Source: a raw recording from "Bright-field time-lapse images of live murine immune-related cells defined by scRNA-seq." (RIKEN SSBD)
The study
Single live mouse cells were filmed in bright field, then isolated by an automated cell picker and profiled by single-cell RNA sequencing, which gave each cell its type. One set covers three cell lines (T cell, leukemia, hematopoietic progenitor); the other covers primary peripheral blood mononuclear cells (CD4+ T, CD8+ T and B cells).

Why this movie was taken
It is one of many recordings in a collection pairing a cell's label-free appearance over time with its sequencing-defined type; it was not chosen for any event. It follows one primary blood B cell. No treatment, stimulus or control is recorded; medium, temperature and substrate are unknown. Imaging was greyscale transmitted light, Nikon Ti2-E inverted microscope, 20x objective, one focal plane. Brightness is optical contrast and depends on focus; there is no reporter. There are 30 frames, 1 min apart, 0 to 29 min. The single panel is a 32 x 32 µm crop, enlarged 4x to 0.08 µm per pixel, so fine detail is interpolated. Contrast is fixed; no frames were dropped or averaged. The crop appears to be re-centred on the cell in each frame (inferred), so travel across the dish cannot be read. Any other cell in view is of unknown type.

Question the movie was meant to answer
What do the shape, size, outline and internal texture of this B cell look like over 29 min, and do they change?

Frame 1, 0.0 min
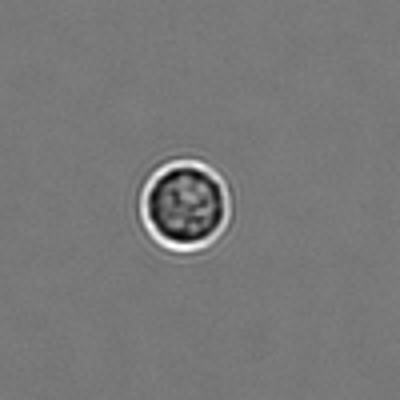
This is a single primary mouse B cell from blood, its identity assigned afterwards by RNA sequencing. Circulating B cells are mostly quiescent: a large nucleus of largely condensed chromatin fills most of the cell, leaving a thin rim of cytoplasm with a few mitochondria and little secretory membrane. Beneath the plasma membrane, a contractile actin cortex, linked to the membrane by ezrin-family proteins, holds the cell round and supports short microvilli, too fine to resolve here. In other work, chemokine or integrin signals make B cells polarise and crawl, and antigen makes them spread, then enlarge over many hours. No stimulus is recorded here, so the movie probes baseline behaviour: whether the cell keeps its shape, size and internal arrangement over half an hour.

At the start the cell is rounded, unpolarised and apparently intact, with a smooth, nearly circular outline about 6–7 µm across, the size expected of a small resting lymphocyte. It shows no leading edge, uropod or blebs, and no neighbour touches it, so its cortical tension is probably about even all round. The mottled interior probably combines chromatin clumps with overlying organelles, though without a stain they cannot be separated, and focus affects their contrast. Roundness alone does not prove quiescence; weak adhesion would look similar.

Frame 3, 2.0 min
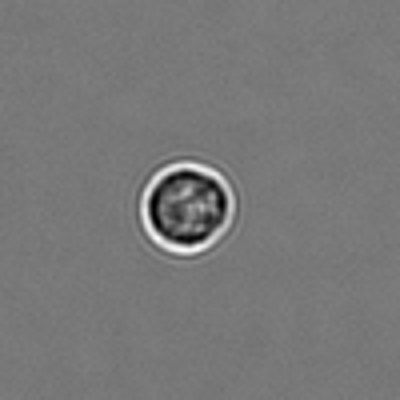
The B cell's cortex is probably not entirely static: by 2 min one side bows out slightly between two flattened shoulders, after a nearly round outline at 1 min. The cell is only about 0.3 µm wider along that axis and unchanged across it, so this looks like a small local deformation rather than growth or swelling. A weak patch of actomyosin cortex could yield to internal pressure, or a little actin polymerisation could push the membrane outward. Either fits a change within a minute, but one frame cannot separate them or show that the bulge will last. It is not yet a leading edge, though it weakens the earlier suggestion of even cortical tension.

The interior mottling is rearranged at each one-minute step, with no feature that can be followed confidently. Organelle movement, or the nucleus or the whole loosely attached cell turning, could each do this; slight focus drift could add to it.

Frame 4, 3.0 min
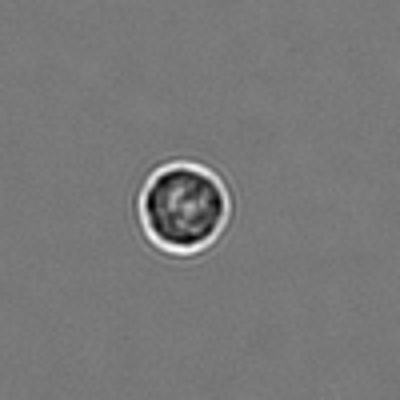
The B cell has largely lost the bulge seen a minute ago and is close to round again. Its width along that axis is down by about 0.2 µm while the other axis is nearly unchanged, so the deformation was brief and the cell neither grew nor began to polarise. Cortical recoil could explain this: in other cells, actin regrows under a weak patch of membrane and myosin pulls it back in within a minute or two. A short-lived actin-driven protrusion could also collapse this fast. Faintly flattened stretches remain along the outline, so tension may still be slightly uneven, but they are near the limit of what can be resolved.

The interior is not fully rearranged this time. Several pale and dark patches fit their 2 min arrangement after a small counterclockwise turn of about 10–15° in the image plane, so the larger chromatin and organelle structures probably stayed in place while the cell turned slightly. Such a small in-plane turn would have kept the bulge in profile, which favours real flattening over the bulge simply turning out of view. Other patches differ, leaving room for slight tilt, organelle motion or focus change.

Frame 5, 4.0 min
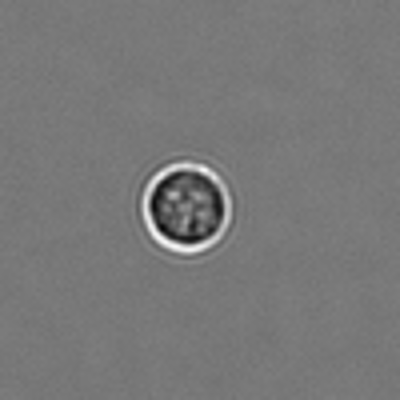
The B cell has settled back to a smooth, nearly circular outline, and the bulge has not returned. Its diameter is within about 0.2 µm of the previous minute, so it is neither swelling nor spreading. The faint flattening seen at 3 min is less evident, which fits a cortex whose tension has evened out, although a round profile could also result from the cell turning.

The interior keeps changing while the shape holds: a curved band near the centre has given way to several separate patches. Interphase chromatin usually shifts well under a micron in a minute, so chromatin remodelling is an unlikely cause. Rotation is probably a better explanation, since thermal motion alone could turn a freely resting cell this small by tens of degrees per minute in watery medium. Organelle movement could contribute, as could a slight focus change, though the rim's similar contrast argues against a large one.

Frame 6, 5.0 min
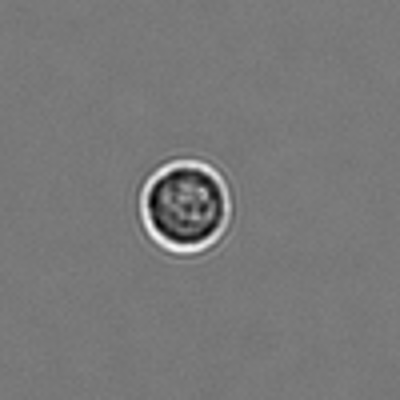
The B cell keeps its shape and size while its interior takes on another arrangement, so its cortex still seems to hold against internal pressure with no sign of polarising. The outline stays nearly circular, with at most a trace of flattening on one side, and the diameter differs from the previous minute by less than 0.2 µm, too little to call swelling. The bulge seen at 2 min has now been absent for two minutes, which supports a passing deformation rather than the start of a protrusion.

Inside, the separate patches have given way to finer mottling, with a compact bright spot near the periphery and faint arcs following the opposite edge. The spot could be a small organelle or a chromatin clump, and the arcs might mark the nuclear margin, though diffraction from the rim can produce similar arcs. Rotation remains the likelier cause, but no feature can be tracked to prove it, and the slightly broader rim leaves room for a small focus shift.

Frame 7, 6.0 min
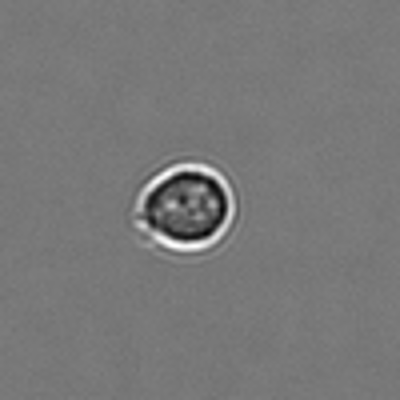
The B cell has broken its round symmetry within a minute: it is now a teardrop, with one rounded end and one tapering to a blunt point where the rim is interrupted by a small projection. It is roughly 0.7 µm longer along that axis and 0.4 µm narrower across it, while its projected area is almost unchanged, so it has probably redistributed its contents rather than swelled.

Actomyosin contraction at the narrow end could produce this, as in the uropod of a polarised lymphocyte. In its favour, another blood B cell filmed in the same collection repeatedly forms a similar taper with a small projection breaking the rim, then rounds up. Alternatively, actin could be pushing out a protrusion there, or the tip could be a membrane tether anchored to the dish and pulling the cell out of round. An attached vesicle or particle might account for the broken rim, but not easily for the tapering body. The tip could also have been hidden along the viewing axis and turned into profile. Direction of travel is unreadable, so neither end can be called the front.

The interior looks different again, now alongside real deformation, so rotation is no longer the clearly favoured explanation for this step.

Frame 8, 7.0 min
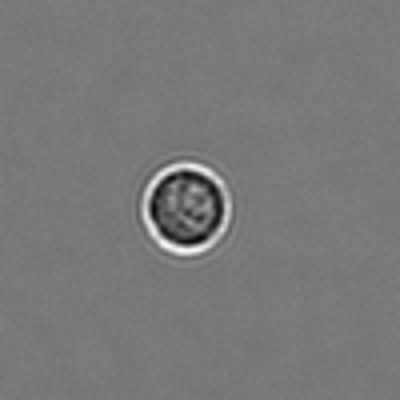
The B cell has rounded up again within a minute, so the teardrop was a short-lived deformation rather than stable polarisation. The taper and projection are gone and the rim is unbroken. The long axis has shortened by about 0.7 µm while the other has widened by about 0.5 µm, leaving the projected area nearly unchanged, as expected if the cell redistributed its contents without gaining or losing volume.

The widening argues against the tip merely turning out of view: a teardrop seen end-on should look about as narrow as its short axis, unless it was flattened. Real recoil is more likely, with cortical tension restoring the sphere once local contraction relaxed, a protrusion collapsed or a tether let go. The frames cannot separate these, nor show whether the projection was withdrawn, shed or carried out of profile. A trace of flattening remains near its former site.

The interior does not match the teardrop view, but it does match the 5 min view turned clockwise by about 25°, and the thickenings of the dark margin fit the same turn. The larger chromatin and organelle structures therefore probably came through the deformation in place, as expected of an elastic change of shape rather than a reshuffling of the contents.

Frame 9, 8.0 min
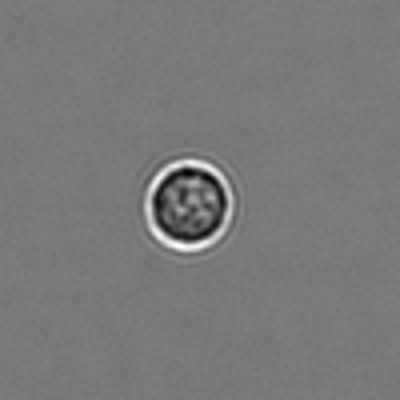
The B cell holds the round shape it regained a minute ago, so its cortex appears to have returned to nearly even tension after the teardrop episode. Both diameters are within about 0.1 µm of the previous minute, the rim is unbroken and no projection has re-formed. Either the contraction, protrusion or tether behind the teardrop has gone, or it is too weak to deform the cell. Slight corners remain in the outline, near the limit of what can be resolved.

The interior still changes while the shape holds, so deformation is not needed to rearrange it. Most pale and dark patches fit their 7 min arrangement after a counterclockwise turn of about 30° in the image plane. The contents therefore probably turned together, since independently moving organelles should scatter. The thickenings of the dark margin fit the turn only weakly, so this step alone cannot tell a turn of the whole cell from a turn of its nucleus, and slight tilt or focus change could still alter some patches.

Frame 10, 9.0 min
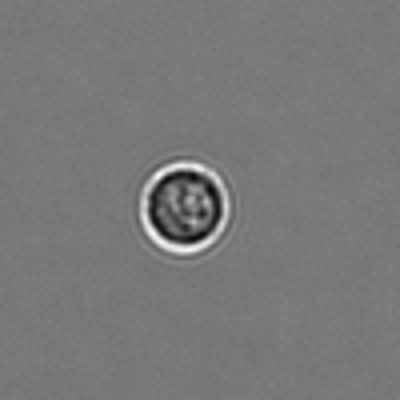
The B cell again holds its round shape while its contents appear to turn as a unit. This frame gives the clearest support so far for rotation. Both diameters are unchanged to within about 0.1 µm and nothing projects from the rim, so the cortex has now stayed near even tension for two minutes since rounding up.

Inside, several dark and pale patches match the previous minute, most of them turned clockwise by about 20° around the cell centre. Independently moving organelles would not be expected to do this. Thickenings of the dark margin shift the same way, so the whole cell probably turned, although rotation of the nucleus inside a still cortex remains possible. The turn reverses that of the minute before, so the interior is almost back to its 7 min arrangement. That return means the patches kept their places for at least two minutes. A reversing turn fits passive thermal swivelling of a weakly attached cell. Some patches do not match, so slight tilt, organelle movement or focus may also contribute.

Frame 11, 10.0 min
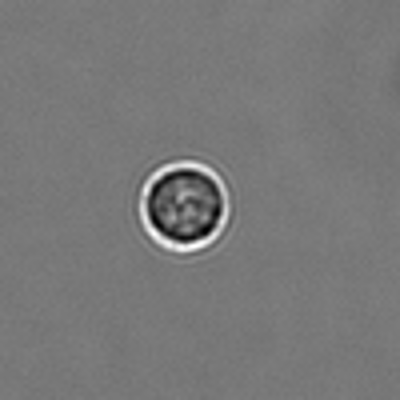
The B cell has probably spun as one body, by roughly 85° clockwise as viewed, in the image plane, while its cortex kept it round. A large turn can look like a new interior, but several pale and dark patches, including a curved pale band, fit their 9 min arrangement after this turn, and fit their 8 min arrangement even better after a turn of about 105°, as the two successive turns require. The thickenings of the dark margin fit the same rotation, favouring a turn of the whole cell over a nucleus turning within a still cortex.

A cell this small in watery medium could turn this far in a minute by thermal motion, perhaps helped by fluid flow, if adhesion is weak. Active propulsion is not needed: the cell has no protrusion and its diameter is unchanged. The interior patches are fainter, so slight tilt or focus change probably adds to the rotation.

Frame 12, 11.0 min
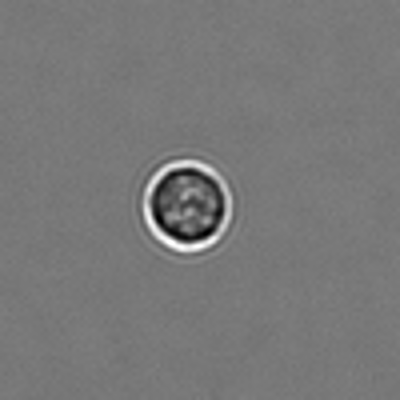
The B cell has nearly stopped turning, and its interior pattern holds from one minute to the next, more clearly than at any earlier step. The curved pale band, the dark chevron beneath it and several pale patches toward the edge keep their mutual arrangement, turned clockwise by only about 5–10°. This suggests that the larger structures, probably chromatin clumps and overlying organelles, can stay in place for at least a minute, so the earlier rearrangements probably owed more to whole-cell tumbling than to internal remodelling.

A turn of roughly 80° followed by one this small fits random thermal rotation, which varies widely between minutes. A brief weak adhesion or a drop in fluid flow could also have slowed it. Some patches are sharper, suggesting a slight tilt or focus change.

The cortex still holds the cell's size, with diameters within 0.1 µm. Slight flattening beside a faint corner hints at uneven tension, but is near the resolution limit.

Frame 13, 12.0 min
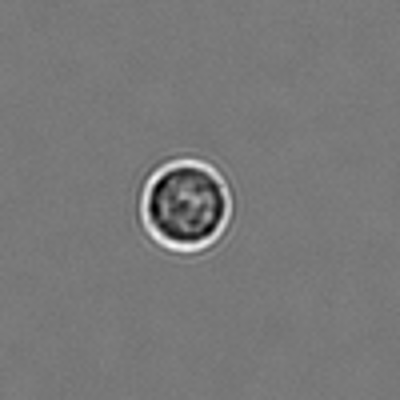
The B cell keeps its rounded shape, but its interior no longer holds the pattern that persisted from 10 to 11 min. A pale band and dark patches still lie near the centre, yet no single in-plane turn fits them together with the peripheral patches and the thickened dark margin, now strongest along a different side. The cell has probably tilted out of the image plane, bringing other chromatin and organelles into view, as expected if random tumbling resumed after the near-stop. Organelle movement or slight focus change could contribute.

The slight corner seen at 11 min has smoothed out and the diameters differ by no more than about 0.2 µm, so the cortex shows no sign of losing control of shape or volume. A tiny notch now interrupts the rim on one side. It could be a small membrane fold, protrusion or attached vesicle, perhaps carried into profile by the tilt. Unlike the broken rim at 6 min, it comes with no taper, so nothing here indicates polarisation.

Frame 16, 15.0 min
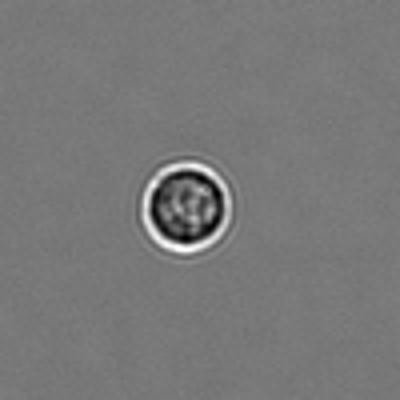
The B cell stays round and unpolarised from 12 to 15 min while its interior keeps swinging between views, so its cortex still resists lasting deformation. The diameters vary by only about 0.2 µm without a trend, and faint corners come and go near the resolution limit.

Between 12 and 13 min, the patches and dark margin fit a clockwise turn of about 20°. At 14 min the 13 min view is lost, but the curved pale band and dark chevron of 10–11 min are back, turned clockwise by only about 15° from 11 min. The 12–13 min views were therefore probably a tilt out of the image plane, later reversed, rather than internal remodelling. By 15 min the same pattern has turned by roughly 100° counterclockwise, with the dark margin following, so the whole cell probably turned. A small cell could do this by thermal motion, perhaps helped by flow. The return of a recognisable view means that the larger chromatin and organelle structures kept their arrangement for several minutes.

The tiny notch has gone by 13 min. A purely in-plane turn should have kept it in profile, so a membrane fold or protrusion may have flattened or an attached vesicle may have come away; slight tilt could also hide it. No taper or leading edge follows.

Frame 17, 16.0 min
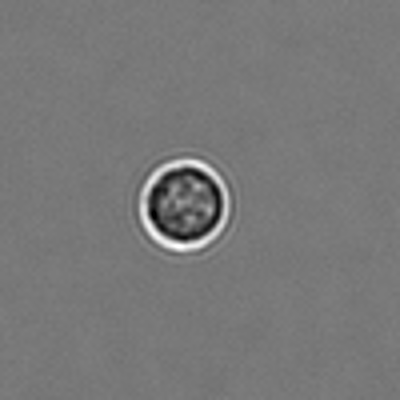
The B cell appears to have almost stopped turning again, so much of its interior pattern carries over between minutes, as at 10–11 min. Pale patches near two parts of the edge, another below the centre and dark patches above and beside it keep roughly the same positions relative to one another, with no more than a few degrees of in-plane turn. The thickenings of the dark margin also stay put, which favours a pause of the whole cell. The pause fits the view that the larger chromatin and organelle structures keep their arrangement, while turning and tilting of the cell cause much of the change at other steps. Chance variation in thermal rotation or brief weak adhesion could explain the pause.

The match is incomplete: central patches shift by a few tenths of a micron, some contrast fades and a new dark spot appears at the margin. A slight tilt, local organelle movement or focus change could cause this. The cortex still holds the cell round, with diameters within about 0.2 µm and no projection.

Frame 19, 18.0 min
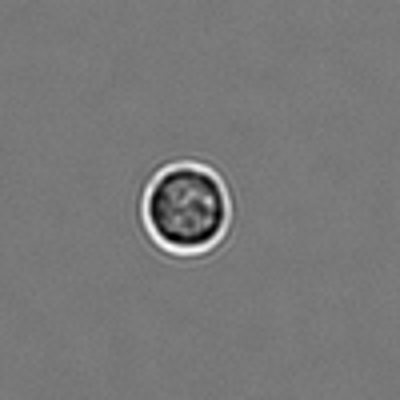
The B cell's pause in turning has ended, although the cortex keeps the cell compact and unpolarised. Between 16 and 17 min most of the interior fits a clockwise turn of about 50° in the image plane, and the thickenings of the dark margin fit the same turn, so the whole cell probably turned. The pale and dark patches keep their mutual arrangement through it, which again argues against remodelling of chromatin or scattering of organelles.

Between 17 and 18 min the match is weak. A small counterclockwise turn fits part of the interior and margin, but a compact bright spot now stands near one edge and the pale area near the centre is gone. The cell has probably tilted as well, bringing other structures into view, with local organelle movement or a slight focus change as alternatives. A bright spot alone does not identify a new organelle.

By 18 min the side nearest the bright spot is slightly flattened and its rim is fainter. Cortical tension might be uneven there, but tilt could also show this, and the diameters stay within about 0.2 µm. Nothing projects from the cell, so the change is not evidence of crawling or activation.

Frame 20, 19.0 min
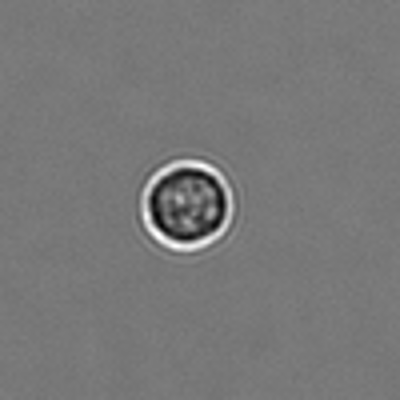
The B cell has probably tilted back and turned slightly counterclockwise. The match to 18 min is weak, but most of the interior fits its 17 min arrangement turned counterclockwise by about 30°, and the thickenings of the dark margin fit a counterclockwise turn of about 20° since 18 min. The 18 min view was therefore probably a brief tilt, and the bright spot seen then could be a structure that rolled into and partly out of view. Organelle movement or focus change remain alternatives.

The cortex keeps the cell compact but not perfectly round: it measures about 6.2 by 5.8 µm, slightly more elongated than a minute ago, with no clear change in area. A flattened stretch now lies on another side, about a quarter turn clockwise from the one at 18 min, the opposite sense to the interior. It was probably not simply carried round by the turn, so cortical tension may have become briefly uneven there, although tilt could also bring a flat side into profile. Nothing projects to suggest polarisation.

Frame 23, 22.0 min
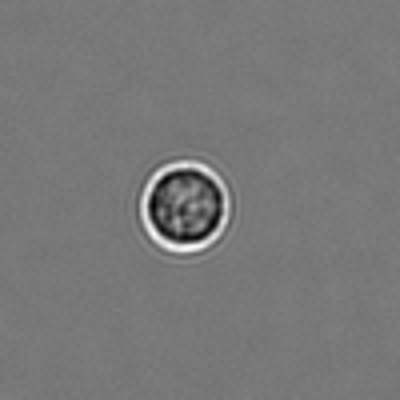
The B cell probably rocks back and forth through small turns and tilts, while its cortex holds it round. From 19 to 20 min most of the interior fits a clockwise turn of about 40°, incompletely, so some tilt probably accompanied it. At 21 min the view is closer to that of 19 min, turned clockwise by about 15°. At 22 min it is closer to that of 20 min, turned counterclockwise by about 10°, with the dark margin agreeing. Chromatin and organelles that had truly been reshuffled would not return to earlier arrangements in this way, so the alternation more likely reflects the cell tipping between two views. Random thermal rotation could reverse like this, and slight restraint by a weak attachment would make returns more likely.

The flattened side seen at 19 min has smoothed out by 20 min and is not clear at 21 min, so any uneven cortical tension there was brief, although tilt could also have hidden it. The cell's longest diameter is only about 0.2 µm shorter by 22 min than at 21 min, with no protrusion, so neither shrinkage nor polarisation is established.

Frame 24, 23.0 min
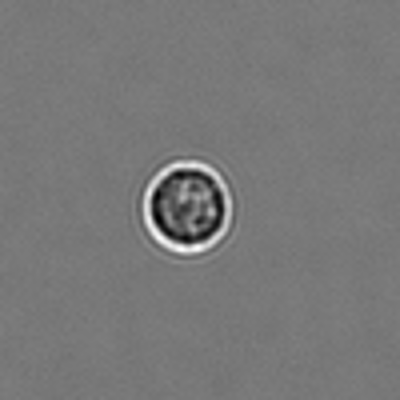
The B cell has probably tipped back to a view it showed before, while its cortex kept its shape and size. The step from 22 min is not a clean turn: the dark margin fits a counterclockwise turn of about 30°, but the interior fits this only partly, as expected if tilt came with it. The match to earlier minutes is much clearer. The pattern fits that of 21 min turned counterclockwise by about 15°, and that of 12 min, eleven minutes earlier, turned by about as much, patch for patch and with the dark margin agreeing.

Such a close return means that the larger chromatin and organelle structures have probably kept their arrangement for more than ten minutes, and that most change in the interior comes from the cell turning and tilting. Turns go both ways, which argues against steady one-way spinning and fits thermal motion. Returning to the same view may also mean that the cell is not free to tumble in every direction, perhaps because of a weak contact with the dish or uneven weight.

Diameters stay within about 0.1–0.2 µm of before, and nothing projects.

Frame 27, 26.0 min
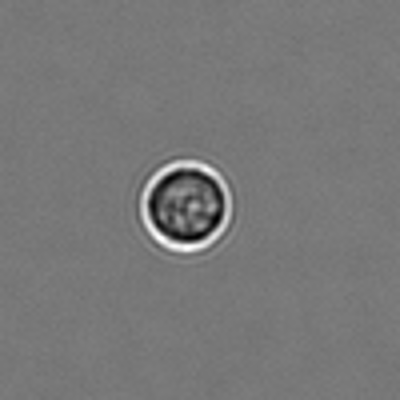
The B cell keeps turning back and forth with some tilt, while its cortex keeps it compact and unpolarised. Between 23 and 24 min part of the interior and margin fits a clockwise turn of about 45–55°. From 24 to 25 min only a partial match remains, near 10° clockwise, so tilt probably dominates. From 25 to 26 min the patches and the dark margin fit a counterclockwise turn of about 35°. The 26 min view also matches that of 24 min turned counterclockwise by about 20°, and that of 20 min turned by about 15°. A reversing tilt and turn explains these returns more simply than chromatin and organelles scattering and reassembling.

At 25 min a compact bright spot sits against the dark margin and the outline is faintly angular; both are gone a minute later. An organelle, surface fold or vesicle could have rolled through view, but no protrusion follows.

The diameters stay between about 5.9 and 6.1 µm, so the cell shows neither swelling nor lasting elongation.

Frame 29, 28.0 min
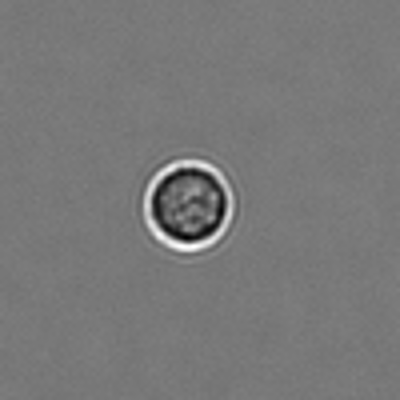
The B cell keeps turning, while its cortex holds it compact and unpolarised. Between 26 and 27 min the interior partly fits a clockwise turn of about 60° in the image plane, the dark margin fits the same turn, and both views also match earlier ones at 10–11 min, which supports it. Nested pale and dark arches and a compact bright spot by the margin come with this view, so some tilt probably accompanied the turn. Between 27 and 28 min the interior and margin fit a counterclockwise turn of about 30°, less closely, and the bright spot fades. A turn with slight tilt could do this, and the softer internal contrast leaves room for a focus change or organelle movement.

At 27 min one side is slightly flattened with a thinner rim, but this has mostly recovered by 28 min, so any uneven cortical tension was brief. Both diameters stay within about 0.2 µm and nothing projects, giving no sign of swelling, spreading or crawling.

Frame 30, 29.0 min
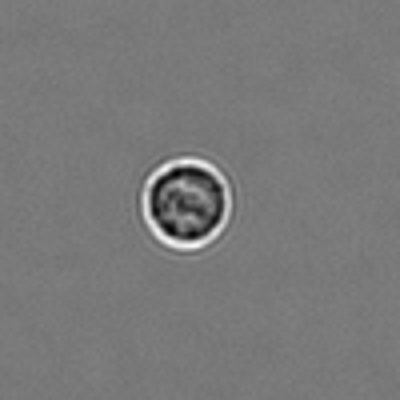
The B cell ends the movie compact, unpolarised and apparently intact, with its interior seen from a different angle again. No single turn or shift joins this view clearly to that of 28 min. It resembles the 27 min view more, with the arches and dark margin nearly in place or turned counterclockwise by about 10°, so the cell has probably tipped back. The resemblance is moderate, and the stronger internal contrast means that focus change or organelle movement may contribute. Dark clumps along the margin could be chromatin or organelles tilted into view near the cell edge.

The diameters stay within about 0.2 µm of the previous minute, and nothing projects. Over 29 min, the cortex has therefore kept size nearly constant and recovered from brief deformations, most clearly the 6 min teardrop, without sustained spreading or polarisation. The changing texture is probably mostly the whole cell turning and tilting around a lasting internal arrangement. This fits a quiescent, weakly attached B cell, but without a stimulus or molecular marker it cannot show activation state.

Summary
A resting blood B cell is mostly nucleus, enclosed by a thin rim of cytoplasm and a contractile actin cortex that resists internal pressure and restores roundness. This cell began round and unpolarised, about 6–7 µm across. One side bulged slightly at 2 min and had largely recovered at 3 min. At 6 min the cell became a teardrop with a small projection at its tip, then rounded up by 7 min with little change in projected area, so it probably redistributed its contents without changing volume. Afterwards it showed only faint corners, brief flattening and a tiny notch at 12 min, gone by 13 min.

The interior pattern changed at most steps but kept coming back. It turned clockwise at some steps (about 85° by 10 min, 50° by 17 min) and counterclockwise at others (about 30° by 8 min, 100° by 15 min), and barely turned at 10–11 and 15–16 min. The dark margin mostly turned with it, so the whole cell probably turned. Where a step gave no match, an earlier view often returned: 14 min resembles 11 min, and 23 min resembles 12 min. Turning and tilting of a weakly attached cell probably explain most of the change, with focus and organelle movement contributing. At 29 min the cell was still compact and unpolarised.

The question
The movie answers this largely. Shape, size and outline are clear: this B cell is nearly circular, about 6–7 µm across, with a smooth, mostly unbroken edge. Its diameters usually vary by about 0.2 µm without a trend, as comparing 0, 11, 22 and 29 min shows. The clear exception is 6 min, when the cell is about 0.7 µm longer and 0.4 µm narrower and its rim is broken; 7 min shows recovery. The internal texture is mottled. Its view changes repeatedly, but its coarse arrangement seems to last, since matching views recur more than ten minutes apart. One unstained focal plane cannot separate chromatin from organelles, or exclude finer remodelling. One cell cannot show what is typical: of other blood B cells in the collection, one stays round and another repeatedly deforms.

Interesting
1. The 6 min teardrop could be a brief contraction, a protrusion or a pull from a membrane tether. The deformation is certain; its cause is not. Another B cell in the collection repeatedly makes a similar taper with a projection, so it may be a weak, single bout of the same shape change. Imaging every second with an F-actin and a membrane label, with and without myosin inhibition, while viewing contact with the dish, could separate these.

2. The cell turns irregularly in both directions, and similar views return more often than free thermal tumbling would be expected to give. It may be swivelling and rocking on a weak contact, or be weighted to one side. Confidence is high that it turns and moderate that it is restrained, because tilt cannot be measured. Faster imaging of cells with surface-bound beads and a nuclear dye, compared with fixed cells and similar-sized beads, would test it and show whether the nucleus turns with the surface.

3. The coarse interior pattern probably persists for at least ten minutes, through turning and tilting; across the teardrop too, the 7 min view matches the 5 min view. Confidence is moderate to high for the coarse pattern and low for what it is made of. Tracking labelled chromatin and mitochondria in 3D in gently immobilised cells would test it.

